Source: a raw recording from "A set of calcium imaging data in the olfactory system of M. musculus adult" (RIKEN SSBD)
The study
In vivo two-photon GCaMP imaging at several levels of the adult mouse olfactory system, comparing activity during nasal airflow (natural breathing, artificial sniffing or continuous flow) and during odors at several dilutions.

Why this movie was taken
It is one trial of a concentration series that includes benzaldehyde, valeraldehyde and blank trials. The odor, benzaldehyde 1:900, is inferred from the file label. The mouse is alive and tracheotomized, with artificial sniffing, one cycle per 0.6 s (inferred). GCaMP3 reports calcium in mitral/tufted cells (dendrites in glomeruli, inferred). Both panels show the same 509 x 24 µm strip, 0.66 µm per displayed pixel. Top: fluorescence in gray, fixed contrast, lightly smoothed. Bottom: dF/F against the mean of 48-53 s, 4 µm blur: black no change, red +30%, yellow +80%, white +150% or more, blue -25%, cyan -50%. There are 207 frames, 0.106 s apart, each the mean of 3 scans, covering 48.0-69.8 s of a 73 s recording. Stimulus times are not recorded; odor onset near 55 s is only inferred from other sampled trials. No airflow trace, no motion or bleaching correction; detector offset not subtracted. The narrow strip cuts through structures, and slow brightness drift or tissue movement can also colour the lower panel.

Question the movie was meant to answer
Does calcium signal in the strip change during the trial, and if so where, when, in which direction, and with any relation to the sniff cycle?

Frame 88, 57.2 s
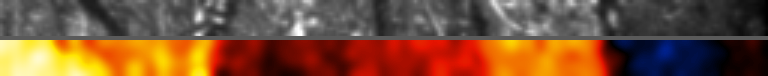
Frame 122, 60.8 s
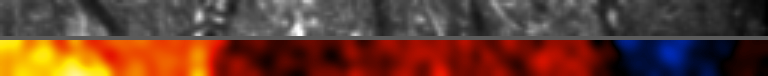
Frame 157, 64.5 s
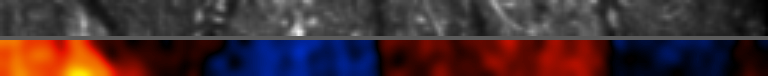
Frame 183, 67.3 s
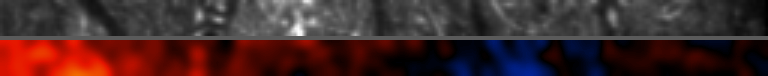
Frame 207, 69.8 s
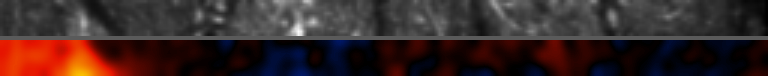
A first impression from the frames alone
After the inferred odor offset, decay stops on a raised shelf. Seen: this tissue is near its own mean before 55 s. It exceeds +100% in odor, drops over about 1-1.5 s after roughly 61.5 s, then stops near +30-40% and stays there for over 6 s, declining only slowly. The kymograph shows a bend near 63 s, which a single decay does not explain. Established: GCaMP3 decays within a few tenths of a second in other cells, so dye kinetics alone cannot hold the shelf. Inference: fast loss of the main drive leaves a second source, such as odor retained in mucus, prolonged receptor signalling, or persistent mitral/tufted depolarization. The earlier trial comparison (raised after each sampled benzaldehyde dilution, not after valeraldehyde or blank) argues against plain drift.

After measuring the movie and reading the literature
After benzaldehyde, one glomerulus keeps following each sniff
In one living mouse's smell centre, one patch of nerve-cell tissue stayed about a third brighter for over five seconds after the inferred end of two of three benzaldehyde puffs (one puff per dilution), still pulsing with each artificial sniff, whereas its response to a single puff of another odor faded completely.

What could not be tested comes first: there is no odor trace, airflow trace, sensory-axon signal or airflow stop in these files, so the cause of the shelf is inference.

The tissue left of the vessel behaves much as the first reader described. Quiet before 55 s, it rises to about +90 to +115% in benzaldehyde 1:900, has adapted to +66% by 59-61 s, drops with a time constant near 1 s after about 61.5 s, and then stays at +32 to +39% to the end. One exponential to zero fits poorly. "Shelf" means a very slow component: it still sinks at 1.3% per second.

It is not drift or slow indicator. Base-to-late displacement is at most 0.1 pixel, other regions return to baseline in the same frames, the raised zone ends at the vessel, the blank stays within a few percent, and valeraldehyde 1:2700 drives the tissue harder yet it returns to zero. The flat shelf is present in 2 of 3 benzaldehyde trials (1:300, 1:900). At 1:2700 there is one slow decay. "Still raised late" holds in 3 of 3; "a shelf" does not. Valeraldehyde was seen once, at one dilution.

The addition is the sniff rhythm. Before odor this tissue hardly follows the 0.6 s cycle (1.3%). On the 1:900 shelf it does so at 5.6-6.8%, at 173-178 degrees from region C, against 173 in odor and -40 before. At 1:300 the rhythm also persists, but its phase is some 57 degrees off at first and then returns. After valeraldehyde the rhythm fades and its phase shifts by 30-50 degrees. So the tail is sniff-locked and nearer the odor phase than the resting one, not exactly phase-preserving.

A silent plateau would not pulse, so I favour continued airflow-gated input, such as lingering benzaldehyde seen through adapted receptors (about 55%). Several results weigh against it. The shelf does not grow with dose. Most other regions recover in this trial. Valeraldehyde, too, leaves after-effects elsewhere in the strip, and in the blank one region falls by 33% and rebounds with the inferred valve times, so switching itself matters. A bulbar afterimage or prolonged receptor signalling remains possible.

The nearest paper I opened, PMC13066794, reports post-odor persistence in mitral/tufted glomeruli, mainly inverted; a same-sign, sniff-locked tail in one region is what is left here. The probable source paper was unreadable and may plot this tail. A photoionisation trace, axon imaging, or stopping airflow just after offset would decide. One mouse, single trials, and fields differing by up to about 14 µm limit every statement.

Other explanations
(a) Persistent depolarisation or circuit afterimage in mitral/tufted cells, about 25%. For: post-odor persistence is reported in the bulb; no dose scaling. Against: a plateau alone would not pulse; raised gain on ordinary airflow drive should show the pre-odor phase (-40 deg), but that pre-odor rhythm is only 1.3% and may be bleed from neighbours, so this argument is weak.
(b) Prolonged receptor signalling with odor gone, about 13%. Sensory axons with mechanical drive could look the same; not separable here.
(c) Slow nasal metabolite (benzaldehyde to benzoic acid): a sub-case of the favoured explanation. Aldehyde conversion in nasal mucosa is established, but reported metabolite responses are weakly sniff-modulated, unlike this shelf.
(d) Indicator kinetics or saturation, <5%. The same region goes from 138% to zero within about 5-6 s after offset with valeraldehyde.
(e) Drift, bleaching, focus, bleed or sniff-locked movement, <3%. Shift at most 0.1 px, blank flat, edge at the vessel, phase nearly opposite to C, rhythm 1.3% before odor under the same pumping. No reference channel exists, so a purely axial shift is excluded only indirectly.

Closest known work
Nearest opened: PMC13066794 (passages): mouse mitral/tufted glomerular GCaMP6f; odor-specific activity lasts many seconds after offset. Same: persistence in glomerular dendrites. Differs: population after-activity inverted relative to the odor response, awake mice, odor timing checked by photoionisation detector; here same sign and sniff-locked. What is left as new: only the sniff-locked, same-sign tail near the odor's phase, in one region. It cites Patterson, Lagier and Carleton 2013 PNAS (odor "afterimage"), which I did not open and which may be closer still.
PMC3610170 (opened in passages): GCaMP2 mitral/tufted responses modelled as sums of sniff-triggered responses; no odor-specific shelf in the passages.
PMC13684750 (opened in passages): nasal metabolism gives slow, weakly sniff-modulated input; no offset tail in the passages.
PMC6768483 (opened in passages): some lateral sensory-axon glomeruli respond after odor delivery; post-odor onset, not a shelf.
PMC3578271 (opened in passages): transient OFF responses in juxtaglomerular neurons.
PMC4219419 and PMC4585128, opened: nothing on offset in matched passages.

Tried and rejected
A first registration failed on a software option and was rerun. Single exponential to zero: rejected for L at 1:300 and 1:900, adequate at 1:2700. Shelf height rising with dose: rejected. Exact phase preservation as a general rule: rejected (57 deg off early at 1:300; valeraldehyde tail shifts 30-50 deg). Benzaldehyde-only after-effects across the strip: rejected (valeraldehyde leaves D, F and the region right of the vessel changed). The strip beside the vessel (L2) as the same structure: not adopted; its valeraldehyde phase is -51 deg against 153 for L. Drift: the method detects field offsets of up to 7 px between trials, so it can see motion.
Could processing make it? Frames average 3 scans (0.106 s), fast enough for a 0.6 s cycle but weakening it slightly and equally at all times. The 4 µm blur can mix edges, not a region 40 µm wide. Clipping at +150% affects only valeraldehyde and 1:300 peaks. The unsubtracted offset changes size, not shape. The excerpt hides 69.8-73 s, so eventual return is unseen. None would raise L after benzaldehyde alone.

